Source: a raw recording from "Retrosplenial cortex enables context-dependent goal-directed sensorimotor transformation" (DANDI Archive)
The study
Thirsty head-fixed mice learn to lick for water within 1 s of a 3 ms single-whisker deflection, but only in one of two background noises, which alternate every 20 trials. A 10 ms tone is always rewarded. The authors ask how context changes cortical activity flow from sensation to movement.

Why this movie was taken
It is one of many task recordings, not chosen for its content. Awake female mouse PB186, left dorsal cortex through the cleared skull, jRGECO1a (line inferred; brighter means more population calcium; blood volume and movement also alter brightness). One dF/F panel, black -3.2% to white +9.3%, relative to each pixel's 25th percentile; no haemodynamic, motion or bleaching correction. Anterior right, lateral up, midline at bottom; top right is outside the brain. Approximate positions (x from left, y from top, %): whisker S1 (36,42), whisker S2 (34,26), auditory (26,18), whisker M1/M2 (70,81), tongue/jaw M1 (74,52), retrosplenial (43,90). 200 frames, 0-29.85 s, 0.15 s each (15 raw frames averaged); pixels 27.8 µm; single cells unresolved. Events: 2.9 s whisker deflection, pink noise (unrewarded); 16.6 s no-stimulus trial; 27.0 s no-stimulus trial, brown noise (whisker rewarded). No lick response in any trial; other movements unlisted.

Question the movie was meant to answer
Where and when does cortical fluorescence change, if at all, around the whisker deflection, in no-stimulus trials and between them?

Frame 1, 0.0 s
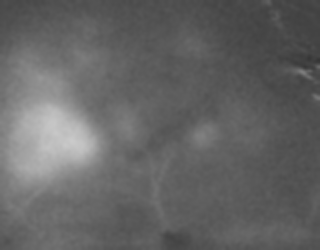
The system is the left dorsal cortex of an awake, thirsty mouse, where excitatory neurons probably carry most of the jRGECO1a signal. When many cells fire in a patch, calcium enters through voltage-gated channels and the sensor brightens, decaying over hundreds of milliseconds, so each pixel reports pooled spiking and neuropil activity. A whisker deflection normally travels through brainstem and thalamus to whisker S1, then within tens of milliseconds to S2 and whisker motor cortex. In trained mice, licking is associated with later tongue/jaw motor activity. The deflection due at 2.9 s comes in the unrewarded noise, so it probes whether the sensory response stays short of the licking areas.

Nearly three seconds before it, the cortex is already active. A broad posterior territory behind whisker S1, probably visual cortex, sits roughly 6% above baseline, with a sharper edge toward S1 and a fainter extension laterally. Whisker S1, S2 and motor cortex are close to baseline, apart from weak foci medial to S1 and in sensorimotor cortex, perhaps a limb representation. This could be spontaneous activity, visual input or an arousal effect; one frame cannot decide. The branching vessel near the midline is a reminder that blood and movement contribute too.

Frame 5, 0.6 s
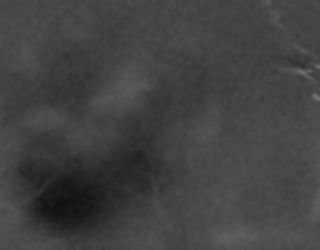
The posterior cortex leaves its active state in two phases: the probable visual territory holds through about 0.15 s, dims over the next 0.3 s, then falls from roughly 4% above baseline to near zero within one 0.15 s step. Meanwhile a trough appears just anterior to whisker S1, shifts medially, and by 0.6 s joins a deeper one in posteromedial cortex, probably medial visual or retrosplenial, about 2% below baseline. Because baseline is the 25th percentile, this means lower than usual, not silent.

A coordinated withdrawal of population firing, with calcium extruded from neurons, is the likeliest cause. Spreading low-activity episodes are known in quiet wakefulness. The last drop is about as fast as jRGECO1a can report: its half-decay is 0.11-0.18 s in transgenic lines and about 0.4 s after viral expression (PMC6181368). A near-complete stop in firing could therefore almost explain it, though movement or blood may add. The sensorimotor focus outlasts the first trough, then fades, and whisker S1 keeps a faint island of signal. No stimulus has occurred, so the deflection will meet a cortex whose state changes within fractions of a second.

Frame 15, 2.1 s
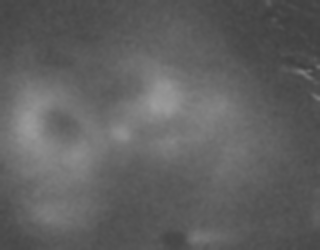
The cortex swings from suppressed to active without a stimulus, and its regions do so out of step. By 0.9 s firing probably picks up in whisker S1 and sensorimotor cortex while the posteromedial trough lifts. At 1.1 s a new trough covers cortex anterior to S1, reaching toward tongue/jaw motor cortex; by 1.4 s most of it has recovered as the probable visual territory drops to nearly 3% below baseline. Somatosensory activity then rises in and just anterior to S1, perhaps in limb or orofacial maps, and motor cortex warms more diffusely. Visual cortex rebounds partly at 1.5 s, sinks again to about 3% below baseline at about 2.0 s, and within a single 0.15 s step reaches up to 4% above it, around a dimmer patch that was also low at 1.1 and 1.7 s, so that patch may recruit less readily.

Such fast reversals fit spontaneous network activity or feedback from an unlisted movement better than slow blood-volume change, though brain motion could add. The adjoining dark and bright patches at the midline are probably vascular or motion-related.

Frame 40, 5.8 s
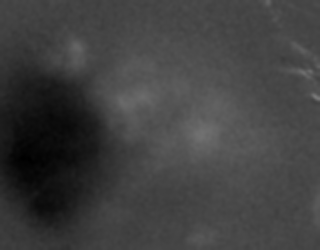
The whisker deflection at 2.9 s lands in a lull and is followed at once by a paired rise in whisker S1 and S2, so a sensory response is probable. By 2.7 s most somatosensory and frontal cortex has quieted. In the first 0.15 s step after the stimulus, S1 rises by about 2.5% and S2 by nearly 2% from just below baseline, the two sharpest local gains anywhere in dorsal cortex. In other work a single-whisker deflection evokes just these two foci (PMC8285666). One trial cannot exclude a chance spontaneous rise. By 3.5 s activity arches from S1 through anterior cortex to the sensorimotor focus at about 4%, as strong as the unprompted rise at 2.1 s, so this later spread need not be sensory. Whisker motor cortex shows no distinct focus and tongue/jaw motor cortex reaches only about 2%, with no lick.

The larger event is posterior: the probable visual territory, already active, reaches about 5% at 3.9 s and persists to about 5.0 s as a posteromedial trough opens. It falls below baseline by 5.3 s, rebounds to nearly 3% for one step at 5.6 s, and drops to about -3% by 5.8 s. Such flicker suits firing stopping and restarting better than blood. The sensorimotor focus flares at 5.3 s, so the suppression is regional.

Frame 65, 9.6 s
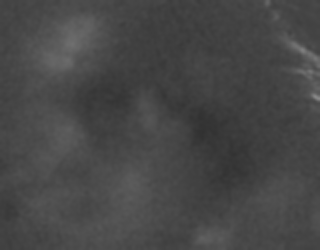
The probable visual cortex swings through another full cycle with no stimulus, from about 3% below baseline at 5.8 s to more than 5% above by 6.5 s, as expected if many neurons resume firing together. By 7.0 s the activity has dimmed to a sharp-edged wedge, while cortex lateral and medial to it sits lower. That outline probably follows the primary visual area, whose neurons stay active longer than their neighbours. Firing there then appears to withdraw, and the trough at 7.8 s extends toward retrosplenial cortex.

Somatosensory cortex now takes over: a focus anterior to whisker S1 at 7.8 s gives way to one in whisker S1 itself at 8.4 s, with an arc reaching forward. Visual cortex joins for only about 0.3 s, near 3% at 8.6-8.7 s, then drops below baseline, and somatosensory activity spreads medially by 9.0 s. Auditory cortex then fires on its own, rising from about 1% at 8.9 s to about 4% at 9.3 s in two neighbouring foci, perhaps separate auditory fields, while visual cortex is suppressed. No tone is recorded here, so this is probably spontaneous or a response to an unlisted sound. By 9.6 s most of the cortex is near baseline, sensorimotor cortex dips slightly, and the auditory signal has halved.

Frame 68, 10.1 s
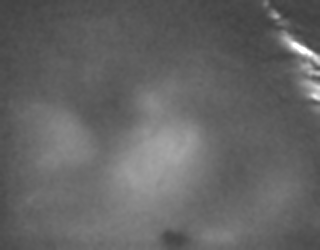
The limb part of sensorimotor cortex, probably forelimb and hindlimb maps, recruits abruptly, and the likeliest trigger is an unlisted body movement. A small focus just anterior to whisker S1, perhaps an orofacial or forelimb map, starts at 9.8 s and extends anteromedially by 9.9 s. Within the next 0.15 s, a broad patch medial and anterior to whisker S1 rises from near baseline to about 4-5% above it. Motor commands, returning touch and proprioceptive input would drive these maps together.

The surrounding cortex lifts by about 1% in the same step, while the brain's edge flares and a midline spot darkens. Brain motion therefore probably adds to the change, although it would not easily produce the limb-shaped patch. Whisker S1 stays comparatively low, so this does not resemble a whisker response. Probable visual cortex had already been brightening since 9.8 s, while auditory cortex faded and a retrosplenial trough opened, then vanished in the general rise.

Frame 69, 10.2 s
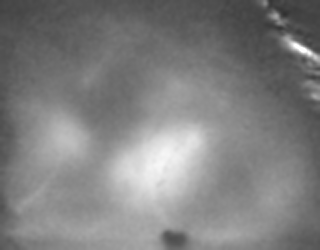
The limb maps nearly double their signal within 0.15 s, from about 4-5% to more than 8% above baseline, so many neurons there are probably still being recruited and calcium is building faster than they clear it. The patch brightens largely in place, with lobes toward the probable hindlimb and forelimb maps, as expected if a movement engages both limbs rather than activity spreading as a wave.

The rest of dorsal cortex joins more weakly. Most areas rise another 1-2%, probable visual cortex reaches about 5-6% in its anterolateral part, and frontal motor cortex and the retrosplenial strip also lift. Known from other work, movement and arousal raise activity across dorsal cortex. Whisker S1 remains a relatively dim gap, further evidence against a whisker-driven event. The edge flare shrinks while the limb patch grows, making brain motion a poorer explanation for that patch, though thin vessel-like streaks and the persistent midline dark spot suggest motion or blood still contributes.

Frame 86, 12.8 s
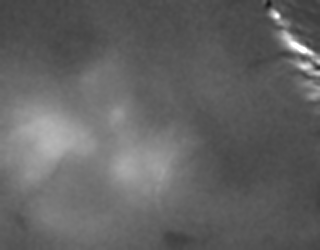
The limb maps sustain the likely movement bout in stages rather than one burst. At 10.4 s the whole limb patch exceeds the display ceiling of 9.3%, a separate focus lights anterior to whisker S1 at about 8%, probably an orofacial map, and frontal cortex, including the tongue/jaw motor region, rises to about 5%. All three ease slightly by 10.8 s and fire again at 11.0 s. The anterolateral, probably forelimb, lobe is strongest by 11.1-11.3 s; by 11.7-12.0 s the strongest activity has moved to the posteromedial, probably hindlimb, lobe, and the orofacial focus has nearly gone. Changing limb use or posture could explain this handover. Facial movement probably drives the orofacial and frontal part; licks between trials are not listed, so licking here can be neither shown nor excluded.

Brain-edge contrast reverses from bright to dark and back while the limb patch stays bright, so motion contributes but explains the patch poorly. The bout then winds down: frontal cortex falls to 1-2% by 12.3 s and the limb signal to about 4-5% by 12.8 s, probably as firing drops and calcium is cleared. Probable visual cortex, which peaked near 7% at 11.9 s, remains near 5%, and a small focus emerges near whisker S1, perhaps from whisking.

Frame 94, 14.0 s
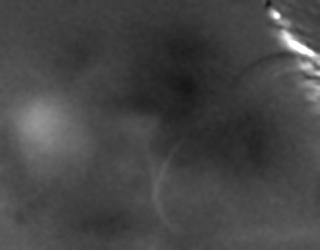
The limb maps leave their active state first, while the probable visual cortex keeps firing, so the likely movement bout ends region by region. The limb patch falls from about 4-5% at 12.8 s to 2-3% at 13.2 s and about 1% by 13.5 s, as expected if recruitment stops and calcium is cleared. Visual cortex holds near 5% until 13.5 s, when a weak focus appears just anterior to whisker S1, perhaps in an orofacial map, and a trough opens posteromedially.

Between 13.5 and 13.8 s the visual activity contracts laterally, and by 14.0 s cortex anterior to S1 and around tongue/jaw motor cortex is 1-2% below baseline. A coordinated drop in firing, similar to the earlier spontaneous troughs, probably starts this. Blood delivered after the bout could deepen it, and the branching vessel that stays visible once the limb signal fades supports a vascular or motion contribution. The midline dark spot that accompanied the bout fades in the same step, so the brain may also be settling back.

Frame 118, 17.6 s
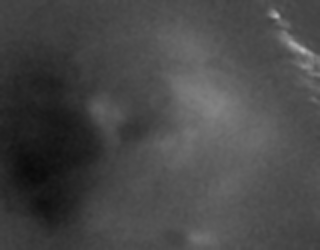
The cortex keeps cycling through regional active and suppressed states, and the no-stimulus trial at 16.6 s falls inside one of these cycles. At 14.1-14.3 s the trough widens until about half of dorsal cortex is more than 1% below baseline, deepest just anterior to whisker S1, and the limb maps are low too. By 14.6 s the limb maps have rebounded to about 5% while cortex lateral and anterior to them stays suppressed, so a second brief movement probably followed the first; the midline dark spot also returns. By 15.2 s that activity has collapsed, and a compact focus has lit behind whisker S1, probably in anterior higher visual areas, beside suppressed posterior visual cortex.

Recruitment then spreads posteriorly, filling much of visual cortex by 16.4 s, when foci also light near whisker S1 and in probable orofacial cortex. Those anterior foci are already fading in the 0.15 s before and around the trial. By 17.0 s visual neurons still hold about 5% while sensorimotor cortex falls below baseline. One step later they drop to near zero and whisker S1 to about -3%, a brief trough that has lifted by 17.4 s. By 17.6 s visual cortex is again about 2% below baseline and anterior sensorimotor cortex about 2% above. With no stimulus or lick, this anterior rise probably reflects spontaneous activity or unlisted movement.

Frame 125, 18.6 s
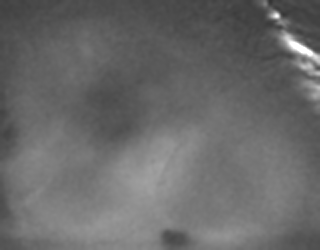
The probable visual cortex fires in a brief pulse, then activity favours whisker and orofacial cortex before a likely body movement engages the limb maps. Visual cortex jumps from about 2% below baseline to 5% above within 0.15 s, then mostly collapses in the next step, leaving a lateral and a posteromedial focus. That fall is near the limit of the sensor, whose half-decay is 0.11-0.18 s in transgenic mice (PMC6181368), so firing probably stopped almost at once. The brain's edge is steady, so gross motion explains it poorly; a non-calcium contribution remains possible.

By 17.9 s foci sit just anterior to whisker S1 and toward tongue/jaw motor cortex. The motor-side focus fades by 18.3 s as visual cortex sinks again, while the one near S1 persists to 18.5 s. Unlisted whisking or facial movement could drive these.

At 18.6 s the limb maps reach about 4% amid a broad rise, whisker S1 dims, and the edge flare and midline dark spot return. This repeats the pattern at 10.1 s, suggesting a new movement bout, with brain motion inflating the rise.

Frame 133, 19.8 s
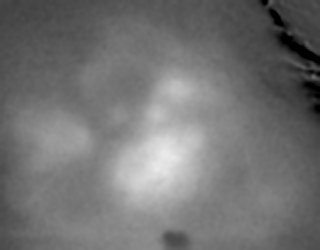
The limb maps fire in two bursts about 1 s apart, with orofacial cortex climbing in between, which supports a renewed movement bout with changing body-part use. The probable hindlimb lobe leads at 18.8 s, at about 7%, while an arc of frontal cortex rises anterior to it. Limb activity then ebbs to roughly 4-5% by 19.4 s, with the forelimb lobe outlasting the hindlimb one, as the probable orofacial focus anterior to whisker S1 climbs to about 6%.

Both limb lobes then climb by about half, from roughly 5% at 19.5 s to more than 8% at their peak by 19.8 s. A small focus lights between limb and orofacial cortex, perhaps a forepaw or facial map, as in grooming, which this movie cannot confirm. The brain's edge had already reversed to dark by 18.9 s and stays dark, so motion explains the second burst poorly.

A compact focus behind whisker S1, probably higher visual cortex, also peaks near 19.4 s and then broadens. Whisker S1 recovers only to about 2-3%, while the frontal arc fades.

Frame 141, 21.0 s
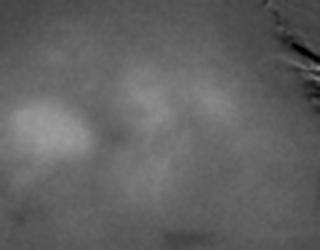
The limb maps fire once more and then disengage, so the likely movement bout ends region by region, as it did near 13 s. The orofacial foci go first, fading within 0.15 s of 19.8 s as the limb patch dims to about 6-7%. By 20.3 s the limb patch is back above 8%, with a small forelimb-side focus, while orofacial cortex stays weak, suggesting renewed limb use. Fine vessel lines appear and the brain's edge briefly lightens, so motion may inflate this peak.

Limb signal then falls to about 6% by 20.6 s and 2-3% by 20.9 s, as expected if firing stops and calcium is cleared. The edge lightens again during this fall, so motion does not simply set limb brightness. Posteromedial cortex dips to about baseline, then partly recovers.

Probable visual cortex keeps firing at 4-5%. A modest focus just anterior to whisker S1 at 20.9 s, then another farther forward, perhaps orofacial, could reflect whisking or facial movement.

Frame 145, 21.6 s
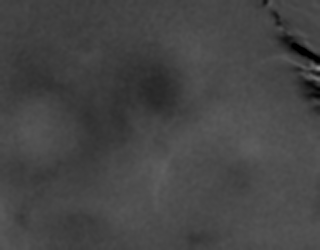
The cortex withdraws from its active state region by region, with the probable visual area leading and somatosensory cortex following. Visual neurons disengage over about 0.5 s: signal falls from roughly 4-5% above baseline at 21.0 s to 2-3%, then near zero, then about 1% below by 21.5 s. A small posteromedial focus outlasts the rest until 21.3 s, and the trough ends up filling much the same territory that had been active, so the drop probably follows area boundaries. The more anterior orofacial focus fades early and the limb maps settle to about 1%.

The focus just anterior to whisker S1 shrinks but persists at about 2% until 21.5 s, then gives way within one step to a trough there. Meanwhile central visual cortex returns slightly above baseline, leaving a low rim that reaches toward S1. With the brain's edge nearly steady, a travelling lull in firing is more likely than gross motion, though so fast a switch may include blood or other non-calcium signal.

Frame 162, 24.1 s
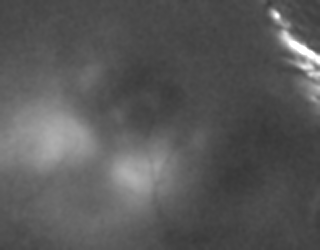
The cortex passes through another unprompted cycle: posterior areas fall silent relative to baseline, frontal cortex activates, then visual and limb areas recruit. At 22.1 s troughs of roughly 2% occupy probable visual and retrosplenial cortex. By 22.5 s the retrosplenial trough has lifted and a modest band of activity crosses anterolateral cortex to the tongue/jaw motor region; facial movement could drive it, but movements between trials are not listed.

Visual neurons re-engage from the posterior rim by 22.7-22.8 s, filling the sharp-edged wedge by 23.3 s as the auditory region rises weakly. That order suggests recruitment spreading through one area. The wedge dims, then reaches about 5% at 24.1 s.

The probable hindlimb map also climbs from near baseline to about 5% over roughly 0.45 s, suggesting a new movement. Its rise is already under way at 23.9 s, just before the brain edge flares, so motion does not simply create it, although the flare and vessel lines mean motion contributes. Frontal cortex stays low, unlike at 10.1 s, and forelimb signal rises only to about 1%, so this movement probably engages fewer body parts.

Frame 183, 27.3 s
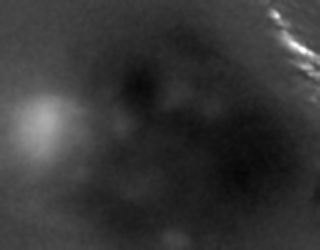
Visual cortex stays engaged while the rest of dorsal cortex slides into one of the movie's broadest low-activity states, which becomes general only just after the no-stimulus trial begins at 27.0 s. The limb signal largely collapses by 24.6 s, suggesting a brief movement at 24.1 s. Visual neurons hold about 3-4% above baseline in their sharp-edged wedge until 26.3 s, while weaker foci shift between cortex near whisker S1/S2 and the tongue/jaw motor region, perhaps reflecting facial movement.

Limb and posteromedial cortex dip by about 1% at 26.4-26.7 s as an active arc surrounds a dimmer centre near whisker S1, but that dip has recovered by 27.0 s. One step later new troughs open anterior to S1 and around tongue/jaw motor cortex. By 27.3 s both are nearly 3% below baseline and about half of the cortex is more than 1% below, leaving a rounded visual focus near 5%. No stimulus was given and similar drops came earlier between trials, so coincidence is likely, but timing alone does not prove it. Withdrawal of shared excitatory drive probably explains the trough, perhaps deepened by blood; the brain's edge changes little, arguing against gross motion. Tongue/jaw motor cortex shows no sign of preparing a lick in the rewarded noise.

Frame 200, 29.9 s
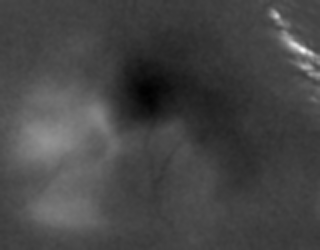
The cortex flickers once, drops into its deepest shared low-activity state, then recovers area by area as the movie ends. At 27.5-27.6 s probable orofacial cortex briefly fires, reaching about 3%, and the focus shifts back toward whisker S1. By 27.8 s this and the 5% visual signal are gone: nearly 80% of the cortex is more than 1% below baseline, and cortex from whisker S1 to tongue/jaw motor cortex reaches the display floor, at least 3.2% below. The forelimb map falls with it to about -3%, while the hindlimb map is partly spared near -1.5%. By 28.2 s the trough has contracted to a straight-edged block just anterior to whisker S1, probably orofacial and anterior whisker maps, with active tissue just behind it. Such boundaries suggest neurons sharing thalamic and local input stop firing together.

Whisker S1 largely refills by 28.9 s, but the anterior trough deepens again at 29.3-29.4 s as visual cortex dips. That reversal, with a steady brain edge, makes slow blood-volume change or gross motion a poor main explanation, though blood may deepen it. Whisker S1 then rebounds to about 2% at 29.6 s. By 29.9 s visual neurons have recovered to about 4% and whisker S1 is near baseline, while cortex anterior to it remains near -3%. Tongue/jaw motor cortex stays low through the response window, consistent with no lick.

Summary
Dorsal cortex works here as a set of linked maps whose neurons enter and leave active states regionally, mostly between task events. When many neurons fire, calcium brightens jRGECO1a; when firing stops, calcium is cleared and the signal falls. Probable visual cortex cycled most often: active at 0.0 s, near or below baseline by 0.6 s, active around 3.9 s, suppressed at 5.8 s, and above 5% again by 6.5 s. Auditory cortex fired alone at 9.3 s without a recorded tone. Probable limb maps activated at 10.1 s, exceeded 9% by 10.4 s and quieted by 13.5 s, with a brief return at 14.6 s. They fired again from 18.6 to about 20.9 s and briefly at 24.1 s. Unlisted body movement is the likeliest cause, with orofacial cortex joining at times. Activity ended region by region. From 27.2 s troughs spread over S1 and frontal cortex, broken by an orofacial flicker at 27.5 s and reaching at least 3.2% below baseline by 27.8 s, while visual cortex dropped and then rebounded to about 4% by 29.9 s.

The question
The movie answers partly. Fluorescence changed continually between trials, most strongly in probable visual cortex and the limb maps (0.0, 10.4, 19.8 s). In the first step after the 2.9 s deflection, whisker S1 rose by about 2.5% and S2 by nearly 2%, the two foci expected from other work (PMC8285666). Several deflections in other calcium recordings of this dataset gave the same pair, and a tdTomato recording did not, so a sensory response is probable, though one trial is not proof. The stronger arch at 3.5 s matched an unprompted rise at 2.1 s and may be spontaneous. No distinct whisker motor focus followed. Around 16.6 s anterior foci were already fading, and a brief trough came at 17.1 s. After the trial began at 27.0 s a broad drop opened within 0.3 s; no stimulus was given, so it is probably coincidental. One deflection, with no rewarded whisker trial, cannot reveal a context effect.

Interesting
1. Visual cortex switched within a sharp-edged territory (7.0, 23.3 s), sometimes within 0.15 s (17.0-17.1, 17.6-17.9 s). Its neurons may share a local or thalamic drive. The switching is clear and its cause uncertain: the falls approach the fastest published jRGECO1a decay (PMC6181368). In a tdTomato mouse the largest one-step falls there, relative to the rest of cortex, were only about 1%, against nearly 5% here. Retinotopic mapping, electrode recordings and a calcium-insensitive fluorophore in the same mouse would test this.

2. Limb maps rose together while whisker S1 stayed relatively dim (10.1-10.2, 18.6 s), and their lobes later alternated. Different limbs may be used in sequence. I am moderately confident, although brain motion accompanied the onsets. Paw and face video with motion correction would test it.

3. The late trough had straight borders just anterior to whisker S1 (28.2 s) and partly spared the hindlimb map, so silence may respect body maps. The pattern is clear, firing loss is probable, and blood may deepen it. Haemodynamic correction, somatotopic mapping, and thalamic and cortical recordings would test it.

